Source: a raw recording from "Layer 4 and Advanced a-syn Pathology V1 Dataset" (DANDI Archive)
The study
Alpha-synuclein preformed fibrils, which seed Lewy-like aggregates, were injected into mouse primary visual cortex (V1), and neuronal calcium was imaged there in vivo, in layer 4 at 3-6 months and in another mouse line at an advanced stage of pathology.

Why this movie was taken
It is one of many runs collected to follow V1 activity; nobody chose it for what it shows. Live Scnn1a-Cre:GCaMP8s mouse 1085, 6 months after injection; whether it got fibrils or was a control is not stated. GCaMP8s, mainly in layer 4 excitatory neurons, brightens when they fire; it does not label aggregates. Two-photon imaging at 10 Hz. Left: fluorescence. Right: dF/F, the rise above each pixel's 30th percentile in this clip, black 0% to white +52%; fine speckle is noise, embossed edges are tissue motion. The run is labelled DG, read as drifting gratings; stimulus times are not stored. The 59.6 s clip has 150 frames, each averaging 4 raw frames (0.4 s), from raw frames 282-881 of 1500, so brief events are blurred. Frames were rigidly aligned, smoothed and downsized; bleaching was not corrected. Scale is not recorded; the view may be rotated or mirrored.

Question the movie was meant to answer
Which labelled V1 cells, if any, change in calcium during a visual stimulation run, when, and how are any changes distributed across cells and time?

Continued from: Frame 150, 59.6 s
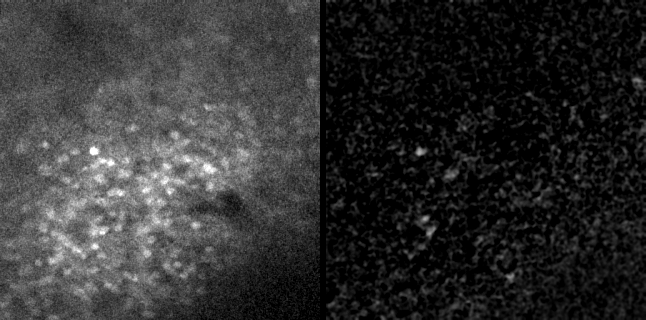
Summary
Layer 4 excitatory neurons receive thalamic input and share it through recurrent excitation under inhibitory control, as known from other work. Their spikes admit calcium, which GCaMP8s reports until it is cleared. Here strong activity stayed sparse and shifted from cell to cell. A small group rose together at 6.0-6.4 s and then separated: the far-edge cell stayed high through 11.2 s. The brightest neuron burst at 6.4-7.6 and 14.8-15.6 s, and in two bouts between 42.0 and 46.8 s. The neuron active at the very start fired again at 19.6-20.8 s, the lower responder of 6.4 s again at 31.2-33.6 s, and a mid-to-lower soma in two surges from 54.0 to 58.4 s. Beneath this, a weaker, regular rhythm ran through the whole clip: the diffuse signal crested about every 4.0 s, by roughly 8% on average, and the upper far-side cell rose with it in 13 of 15 cycles.

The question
Largely answered, apart from stimulus identity. A minority of cells gave large calcium rises, at separate times and lasting from under a second to several seconds. The best evidence is compact rises against low background: the far-edge and lower cells at 8.0 s, the neuron at 20.4 s, the lower responder at 33.2 s, the brightest neuron at 42.4 s and a mid-to-lower cell at 57.2 s. Active cells were scattered, with occasional neighbouring pairs. A second, weaker component was widespread: after removing each cell's surroundings and the field average, 21 of 165 labelled somata still followed the 4 s cycle, against 0-3 at nearby comparison periods from 2.7 to 5 s. Another grating run of this mouse had the same 4 s rhythm, its spontaneous run did not (2 of 165 cells), and three other mice showed a weaker one during gratings. The rhythm is therefore very probably stimulus-locked. Onset, orientation and which large bursts were driven remain unknown; the larger bursts showed no single preferred phase of the cycle. Steady firing could hide within each pixel's baseline, and alpha-synuclein's influence cannot be judged.

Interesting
First, the upper far-side cell fired at nearly the same point of almost every cycle. If gratings changed orientation between cycles, this cell would be broadly tuned, or driven by an onset or offset common to all. I am confident of the rhythm but not of its meaning. Stimulus logs with orientation and blank periods would test it.

Second, the diffuse rhythm scaled mostly with local brightness, and the pattern of visible cells barely changed between bright and dim frames. That favours neuropil and out-of-focus cells over depth shifts, in line with neuropil responses to gratings in other V1 work (PMC5519560). A small even component could be screen light reaching the detector, and stimulus-locked movement is not excluded. Blanking the screen, imaging with the laser off and an inert second fluorophore would separate these.

Third, some neurons held calcium for several seconds, and two did so in bouts about four seconds apart. This probably reflects repeated spiking to successive stimuli or spontaneous firing; abnormal excitability is possible, since cortical cells became overactive after fibril seeding elsewhere (PMC8643497), but this mouse's treatment is unknown. I am fairly sure of the long signals, not of their cause. Spike inference aligned to gratings, and comparison with known controls, would test this.

